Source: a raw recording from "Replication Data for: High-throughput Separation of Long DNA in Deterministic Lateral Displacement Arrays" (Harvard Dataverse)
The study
The authors drive purified, dye-stained DNA by pressure through PDMS micropillar arrays whose rows are slightly shifted, so that objects above a critical size should be pushed sideways while smaller ones follow the flow. They vary DNA length, concentration, flow speed and array design. There are no cells or enzymes; motion is passive.

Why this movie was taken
It is one of a series recorded at different pressures in two devices with different row shifts (1/50 and 1/20), to compare where DNA exits. Here phage T4 DNA (166 kbp, 2.3 µg/mL, 0.9x TE with Pluronic) is in device 1 (row shift 1/50, gaps 2.8 µm, pitch about 18 µm) at a listed 50 mbar; mean gap speed about 160 µm/s is inferred. The view is the outlet region, with flow inferred to run bottom to top. The sample was fed in along one side, next to DNA-free buffer. Grey is widefield fluorescence of YOYO-stained DNA; pillars are unstained. 10x, 1.6 µm/pixel; 220 consecutive frames, 51.7 ms apart (50 ms exposure), 54.28-65.61 s of a 120 s recording. Flow start time is unknown. Light smoothing, fixed contrast, gamma 0.7; brightness is not comparable between movies.

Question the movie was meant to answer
How is T4 DNA distributed across the array outlet at this pressure, and is that distribution steady over time?

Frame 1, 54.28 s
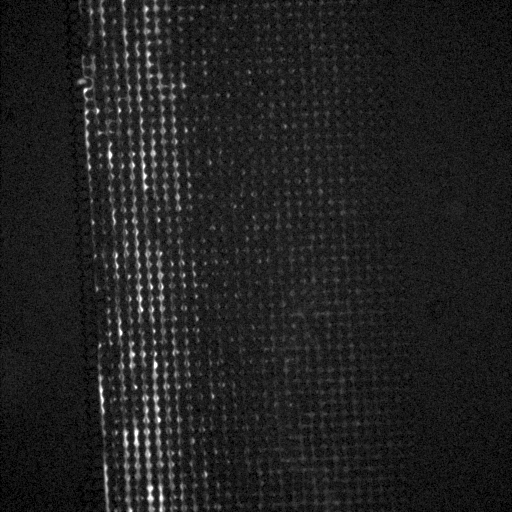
This is a passive sorter rather than a living process: long DNA carried by buffer through a tilted pillar lattice. In a 1/50 array, objects below the critical size zigzag and keep the average flow direction, while larger ones are bumped along the row tilt at each pillar. For hard spheres, the usual empirical formula puts that size near 0.6 µm here. A relaxed T4 coil is a few micrometres across, so it should bump, but it is soft, and shear in the gaps could stretch it and let it slip through. The outlet position therefore tests whether T4 DNA still behaves as a large object at this speed.

The DNA is already unevenly sorted. Most occupies roughly eight to ten of about 29 lanes, beside one array margin, as expected if displaced T4 gathers there. Signal beads up in the wider junctions between pillars and thins through the gaps. Patchy brightness along lanes suggests DNA arrives unevenly. Beyond a fairly sharp edge, a much fainter population fills the remaining lanes and fades only in the last few beside the opposite wall. It is probably shorter fragments or less-displaced DNA, though free dye could contribute. The dark regions beyond both walls are solid PDMS, so they say nothing about DNA-free buffer. A bright spot at the margin may be snagged DNA or debris. One frame cannot show motion or steadiness.

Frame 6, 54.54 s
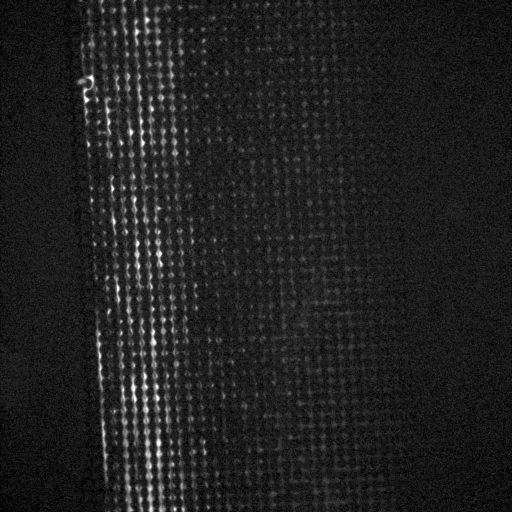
The buffer is carrying T4 DNA steadily through the outlet, and the patches now act as tracers. Bright stretches in the inner lanes advance three to four and a half pillar rows in 0.26 s, from the bottom of the view to the top, which confirms the inferred flow direction. With an 18 µm pitch that is roughly 210-310 µm/s, faster than the inferred 160 µm/s mean, perhaps because that estimate is rough or DNA favours the faster mid-gap stream.

The patches keep their lanes and largely keep their shape, as expected for such large, slowly diffusing coils. This fits bumping but does not prove it: in a 1/50 array a zigzagging molecule would switch lanes only about once per 50 rows. The band's edge also holds, so the lateral distribution stays steady while its contents are replaced.

The bright spot at the margin does not travel. Outermost-lane DNA reaching it bends sideways around the neighbouring pillar, and the brightest part of that bend moves from the outermost lane, just upstream, to the second lane beside the spot. The spot therefore probably plugs the outermost gap, and the hook is DNA being led round it.

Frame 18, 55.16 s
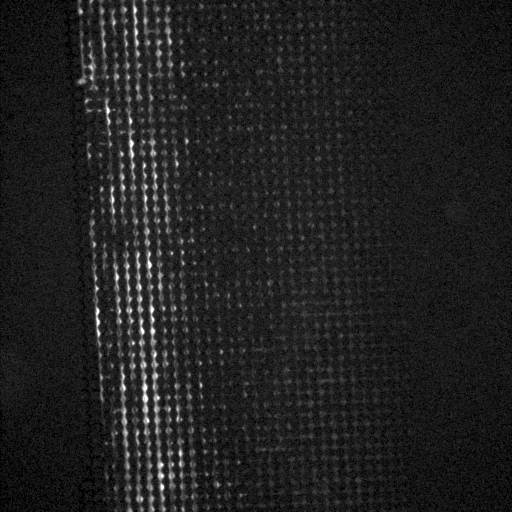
T4 DNA keeps streaming through as separate patches rather than a uniform solution, while its lateral sorting holds. The patches I can follow, including a long one in the outermost lane, advance about eight to ten rows in 0.62 s, roughly 220-280 µm/s, above the inferred mean. Each stays in its lane, and the band's edge does not shift.

Some patches in neighbouring lanes start at nearly the same row, with a thinner stretch ahead of them. The rest of the band shows no comparable match: density in adjacent lanes is almost uncorrelated here. Chance alignment of independently arriving patches is therefore enough, though uneven supply upstream could also contribute.

At the margin, outermost-lane DNA completes its detour round the fixed spot. It passes into the second lane and, for a few tenths of a second, forms rungs between the two lanes just downstream, where a faint strand also reappears in the outermost lane. The plug therefore mostly diverts DNA sideways, with some returning behind it. Two crosswise strands then appear just upstream of the spot, as the next DNA starts its turn.

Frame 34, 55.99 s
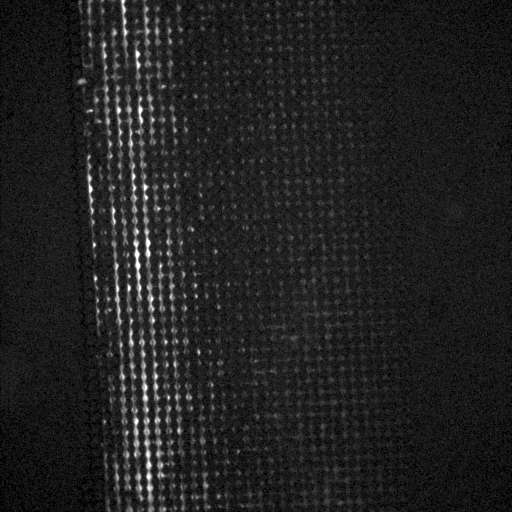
T4 DNA holds its outlet position while uneven packets pass through. One aligned set of patch heads, spanning about five lanes, advances roughly 14 rows in 0.83 s, or about 300 µm/s. The heads stay nearly level for about half a second because those lanes happen to run at similar speeds. Persistence alone does not show that the lanes are linked: an alignment once formed would travel on intact, and density across the band as a whole is not correlated between neighbouring lanes. Pulsed supply remains possible but is not needed. The clearer stretch ahead becomes less distinct as the set moves on.

The long patch in the outermost lane moves slightly more slowly and leaves a nearly empty stretch behind it, so supply there is intermittent.

At the margin, the crosswise strand one to two rows upstream of the fixed spot shrinks as a thin strand runs from it up the second lane. DNA is thus being drawn sideways and carried past the plug. A second short strand then takes its place one row farther upstream and fades the same way. The band edge and faint population do not shift.

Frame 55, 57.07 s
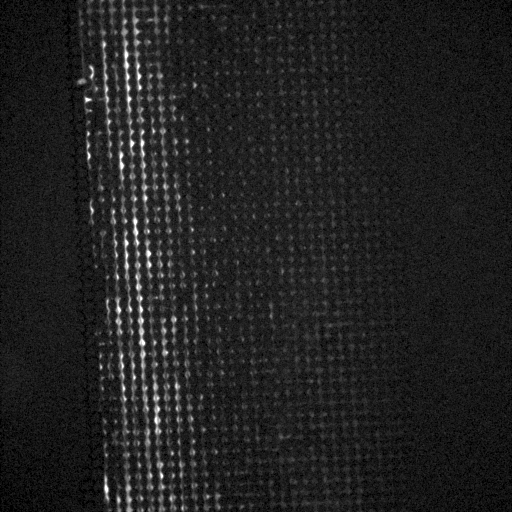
T4 DNA in the outermost lane reaches the plugged gap at the margin and is shunted into the second lane, while inner lanes stream past undisturbed. The long outer patch advances about five rows in 0.57 s, roughly 170 µm/s, against about 240 µm/s for a bright patch two lanes inward.

When its head arrives, the DNA bends crosswise just upstream of the fixed spot and pauses there for about 0.4 s. It then swings round the neighbouring pillar as a bright hook, and by 57.07 s it is travelling up the second lane, a row or more past the spot. Flow is probably being diverted around a blocked gap and pulling the flexible coils through the narrow side passage. Crossing two or three rows takes about half a second, against about 0.2 s in free flow. The fixed spot itself does not change, so the hooks belong to passing DNA rather than to the spot.

Elsewhere, separate patches keep following one another, and the band edge holds. The diversion is local and has not shifted the overall outlet distribution.

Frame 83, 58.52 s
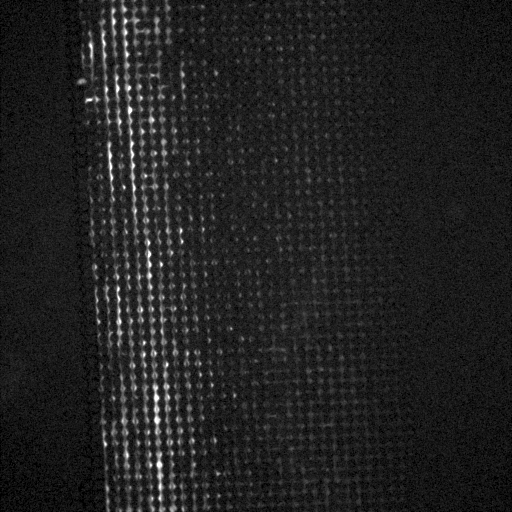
T4 DNA keeps passing in packets, while the outermost lane is repeatedly detoured at the margin. Nearly level patch heads, spanning the outermost two or three lanes, advance about nine rows in 0.7 s (roughly 220 µm/s). With only two or three lanes involved, chance alignment is likely.

A separate bright outer-lane patch, well upstream of the fixed spot, travels at about 240-270 µm/s, close to the inner lanes. Outermost DNA can therefore move at full speed, while DNA within a few rows of the spot slows to about 100-140 µm/s.

At the spot, three batches in succession turn crosswise, hook round the neighbouring pillar and continue as straight streaks up the second lane, speeding up as they leave. Around 57.9-58.3 s, rungs one to two rows downstream reach back to the outermost lane, so part of the DNA refills the lane behind the plug. The spot stays fixed.

Short crosswise strands also bridge some inner lanes, perhaps DNA stretched between streams or draped around pillars. The main band's edge and faint population hold, so these local events have not altered the overall sorting.

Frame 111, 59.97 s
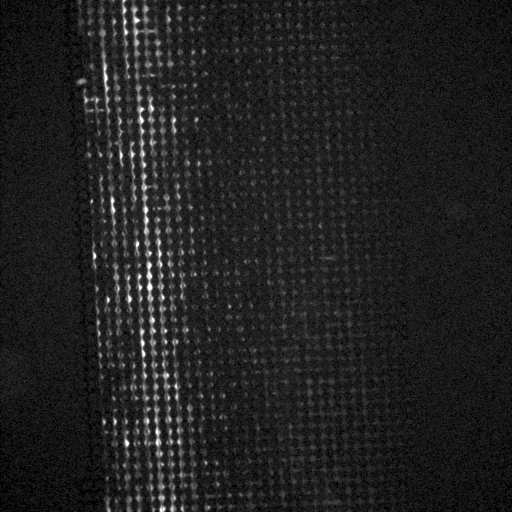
T4 DNA keeps its outlet position while a set of packets crosses the outer lanes and loses its common front. Nearly level patch heads advance about 14 rows in 0.9 s (roughly 240-270 µm/s). By the end of that run the outermost patch trails by a few rows, so lane-to-lane speed differences gradually shear any alignment apart.

Some bright streaks span ten or more rows, roughly 200 µm. A fully extended T4 molecule is about 60-70 µm when stained, and exposure blur adds less than one row, so these streaks must contain many molecules travelling together.

Upstream of the fixed spot, crosswise DNA links the outer lanes over several rows, shifts downstream about two rows in 0.7 s and now forms a ladder between the two outermost lanes. The sideways diversion therefore starts a few rows before the plug, and molecules drawn through the side gaps probably hang on pillars and slip slowly.

A short crosswise strand in the faint population hints that some long DNA travels there too, not only fragments or free dye. The main band's edge still holds.

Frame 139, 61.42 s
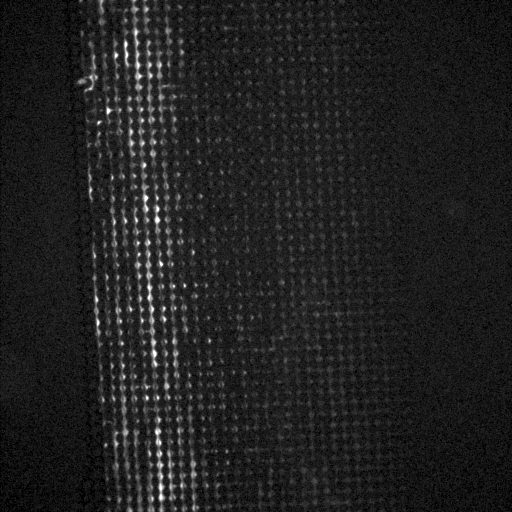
T4 DNA in the outermost lane makes two more detours round the plug at the margin while the main stream stays sorted. The ladder just upstream creeps to the fixed spot, bends into a hook round the neighbouring pillar and crosses into the second lane; from there a strand reaches back to the outermost lane just downstream, as if refilling it. By 60.70 s this DNA has moved on. The next packet arrives and makes the same turn at about 61.1-61.4 s, roughly 1.1 s after the last. Each hook is thus a batch of passing DNA, slowed as it is pulled through the side gap.

Outer-lane DNA runs at roughly 145-185 µm/s in the last 0.7 s, no slower near the spot than farther upstream, so the delay belongs to the final rows. Inner lanes run at about 210-290 µm/s.

Near the band's inner edge, a short crosswise strand keeps showing at the same row for at least 0.7 s while DNA streams past, so a second local defect may be holding or diverting DNA there. Neither the band edge nor the faint population shifts.

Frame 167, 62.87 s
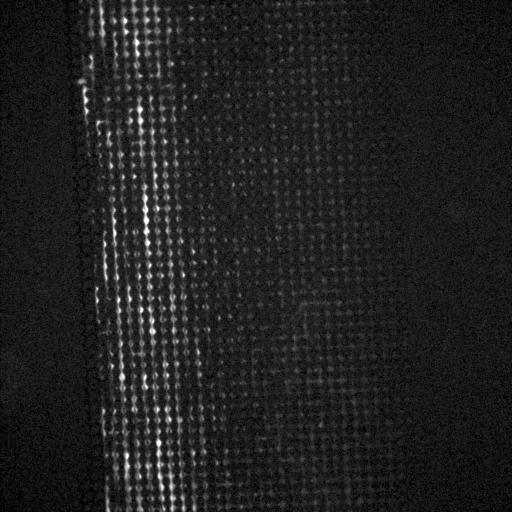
T4 DNA in the outermost lane reaches the plug in separate packets. The first shortens as its leading end stops while its tail keeps advancing, then turns crosswise and hooks at the fixed spot at 62.40 s. By 62.61 s the hook has passed round the pillar, and a compact piece of DNA travels on up the second lane. The next packet holds about 220-250 µm/s all the way to the spot, so there is no extended slow zone ahead of the plug; the delay comes from the sideways turn itself. Inner lanes carry bright DNA at up to about 300 µm/s.

Behind this second packet the outer lane is nearly empty for a dozen rows, so margin supply remains intermittent.

The crosswise strand near the band's inner edge reappears at the same row, strengthening the case for a local defect. In the faint population, a bent crosswise strand spans three or four lanes, supporting some long DNA there. The main band's edge does not shift.

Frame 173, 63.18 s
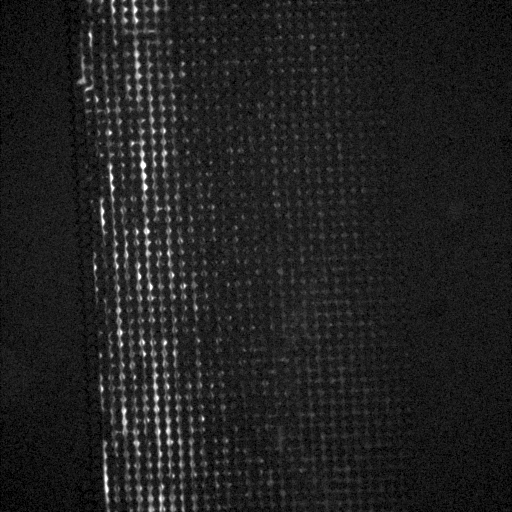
T4 DNA at the margin is held up again at the plug, while the rest of the band flows past. The packet that reached the fixed spot at full speed shortens, turns crosswise by 63.02 s and now forms a hook leading to the second lane. At the same time the spot brightens briefly, and a faint straight strand extends downstream from it in the outermost lane. Some DNA therefore seems to squeeze directly past, so the plug is probably leaky rather than sealed.

Outermost-lane patches advance about four rows in 0.31 s far upstream, but only two or three about 17 rows before the spot, roughly 140 against 230 µm/s, even though the packet ahead of them did not slow until it arrived. DNA within this lane thus travels at different speeds, perhaps depending on how close it runs to the pillars. The second lane's patch also shortens as its head lags its tail. Lanes farther in move at about 240 µm/s.

The defect near the band's inner edge shows a crosswise strand at its usual row. Neither that edge nor the faint population shifts.

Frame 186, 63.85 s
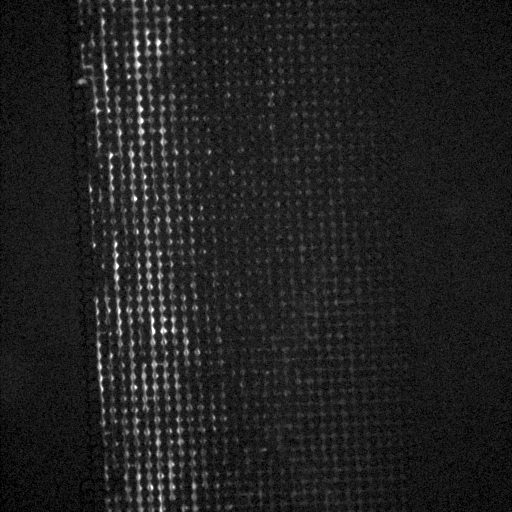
T4 DNA keeps streaming in its sorted band, and several inner lanes now thin out together. About four neighbouring lanes end at nearly the same row, followed by a thinner stretch and another level set of heads, moving as a block by roughly five to six rows in 0.36 s (about 250-300 µm/s). This is the most suggestive shared edge so far, yet density across the band remains uncorrelated between neighbouring lanes over the same interval. A brief dip in supply could produce it; coupling between coils is not shown.

In the outermost lane, a long patch well upstream moves at about 245 µm/s and one nearer the plug at about 155-200 µm/s.

At the plug the hook clears, while bent strands with crosswise rungs appear one to four rows downstream, joining the second lane to the outermost one. Diverted DNA is probably being drawn back into the emptied lane behind the plug, catching on pillars as it crosses before it straightens. The band edge and faint population hold.

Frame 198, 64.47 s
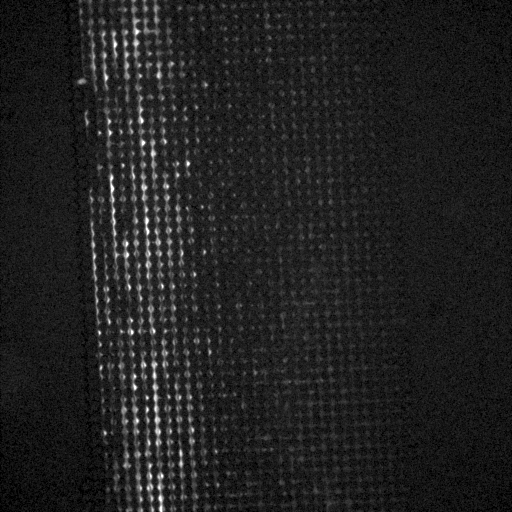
T4 DNA near the margin moves more slowly than DNA deeper in the band, even in lanes where nothing is being diverted. The two outermost lanes average about 130 µm/s over most of the view, against roughly 200-310 µm/s in the next six. A short outermost packet nevertheless approaches the plug at a steady 180 µm/s or so over 0.62 s, while DNA farther upstream in the same lane makes only about 90-135 µm/s. The slowness is therefore not centred on the plug. Wall drag, or DNA running close to the pillars, could cause it.

At the plug, the bent strands clear and only the fixed spot remains, so that batch has been carried on.

Just inside it, about four lanes carry a packet with nearly level heads and tails past the plug at roughly 200-280 µm/s, with no hook forming. Even DNA in the second lane passes as a long, straight streak, so the blockage holds up only what arrives in the outermost lane. The band edge and faint population hold.

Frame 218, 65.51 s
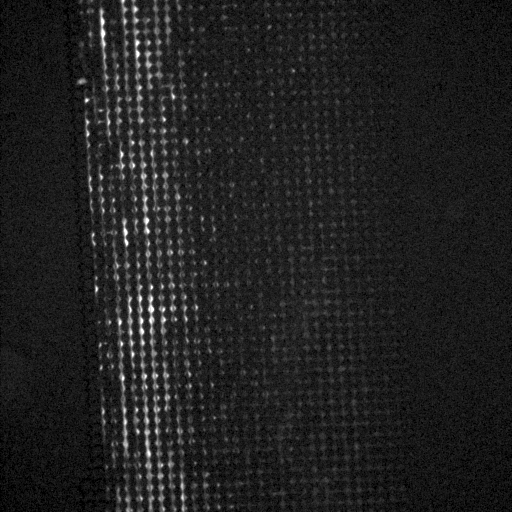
T4 DNA leaves the array still concentrated beside one margin, so over these 11 s the outlet distribution is steady although its contents are constantly renewed. In the third lane from the margin, a long bright patch advances about 15 rows in 1.04 s, roughly 220-265 µm/s, passing the plug unhindered. The long outermost patch makes only about eight rows, near 150 µm/s.

The short packet I followed turns crosswise about two rows before the fixed spot by 64.83 s, pauses there, then thins as a fine strand runs from it up the second lane. Small rungs persist between the second and third lanes, and the spot forms no clear hook. The diversion can therefore begin a couple of rows ahead of the plug.

The sorting can now be read from the whole view. The channel walls step sideways by one pillar column about every 50 rows, yet the band's lane-by-lane profile stays on the same columns over 30 rows. DNA following the mean flow would have shifted by about 0.6 lane, and less than 0.05 is seen. Most of the bright DNA is thus moving with the tilted columns, as displaced objects do.

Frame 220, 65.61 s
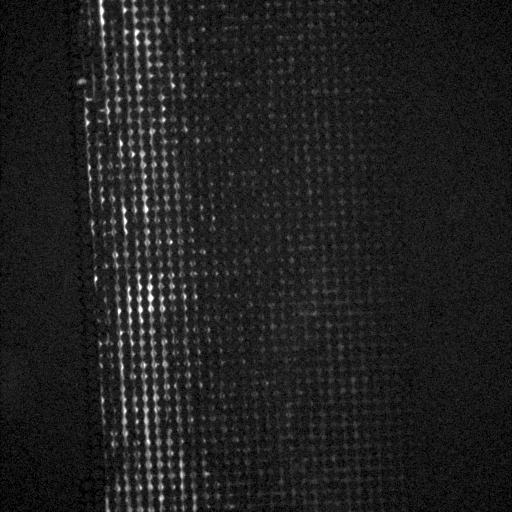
T4 DNA meets the margin plug again while the inner lanes carry on. In 0.1 s, the level inner-lane heads and a short bright patch each advance about one to one and a half rows, consistent with their earlier 220-260 µm/s. Beads at the junctions make so short a step imprecise, so I would not read any change of speed from it.

The head of the long outermost patch does not advance. It stays two rows upstream of the fixed spot and has turned crosswise, meeting a thin straight strand that already runs up the second lane. Flow is probably drawing its leading DNA sideways round the blocked gap, as it did with earlier packets. A small rung about 20 rows farther upstream also holds its row, perhaps another weak catch.

The band edge and faint population do not shift: the detour at the margin leaves the outlet distribution steady over this recording.

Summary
Long DNA is carried passively by buffer through slightly shifted pillar rows. Molecules that behave as large should be bumped sideways row by row, while smaller ones keep the average flow direction. T4 DNA arrives at this outlet already concentrated in about eight to ten of some 29 lanes, beside one margin. A faint population fills the remaining lanes and fades only near the opposite wall (54.28 s). Moving patches confirm the flow direction by 54.54 s, at about 220-290 µm/s in most bright lanes and about 170-190 µm/s in the outermost two, and stay in their lanes. Nearly level patch edges sometimes span several lanes (55.99, 63.85 s), but neighbouring lanes do not vary together on average. At the margin, a fixed spot plugs the outermost gap. Arriving DNA turns crosswise, hooks round the neighbouring pillar, continues up the second lane, and partly returns to the outermost lane downstream (54.54, 57.07, 58.2, 61.42, 62.40, 63.18 s). Signal in the outermost lane falls by more than half beyond the plug. At 65.61 s another packet is turning, while the inner lanes keep flowing and the band edge has not shifted.

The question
At this pressure most T4 DNA signal leaves beside one margin, with a fairly sharp inner edge and a weak population across most of the rest of the array. The distribution is steady over 11 s: the edge does not move and the band's centre drifts inward by only about 0.3 lane. Individual lanes do change; the fifth lane dims by roughly 40% by 61-63 s and then partly recovers, and outermost-lane supply is intermittent. The band also keeps to the same pillar columns over 30 rows, where DNA following the mean flow would have shifted by about 0.6 lane, so most bright DNA is still being displaced here. The movie answers position and short-term steadiness clearly. Longer drift, the inlet position and absolute amounts are untested, and brightness does not count molecules. In the companion recordings at 10 and 100 mbar the signal is centred closer to and farther from the margin respectively, which fits weaker displacement at higher flow but was compared from one recording each.

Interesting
1. Nearly level packet edges look like waves, but the lanes are nearly uncorrelated. Level heads are no commoner than chance; level tails around 63.2-64.0 s may be. Regular DNA waves are known in square arrays from λ DNA at 400 µg/mL, about four times its overlap concentration (PMC10893274); this feed, 2.3 µg/mL of T4, is far more dilute. I am fairly confident that strong coupling is absent here, less so about brief supply dips. Imaging the inlet at the same time and adding tracer beads would test this.

2. A plugged gap turns the outermost lane into a detour (57.07, 61.42, 63.18 s). DNA is held for about 0.2-0.8 s, passes into the second lane and partly refills the lane behind. The sideways passage is seen directly; that the spot is debris or adsorbed DNA, and that pulling round pillars breaks molecules, are guesses. The same spot appears in the 10 and 100 mbar recordings, so it is persistent. High-magnification imaging of sparsely labelled T4, brightfield checks for debris and sizing of outlet DNA by pulsed-field gel would help.

3. The faint population moves as discrete patches, and bent crosswise strands occasionally appear in it (59.97, 62.87 s), so it is not only free dye. Some long DNA may escape full displacement, perhaps because shear stretches it, or because it entered farther from the margin. Confidence is moderate that DNA is present and low that it is full-length T4, since fragments could supply most of the signal. Collecting and sizing this fraction, a dye-only control and tracking single molecules from the inlet would distinguish these.

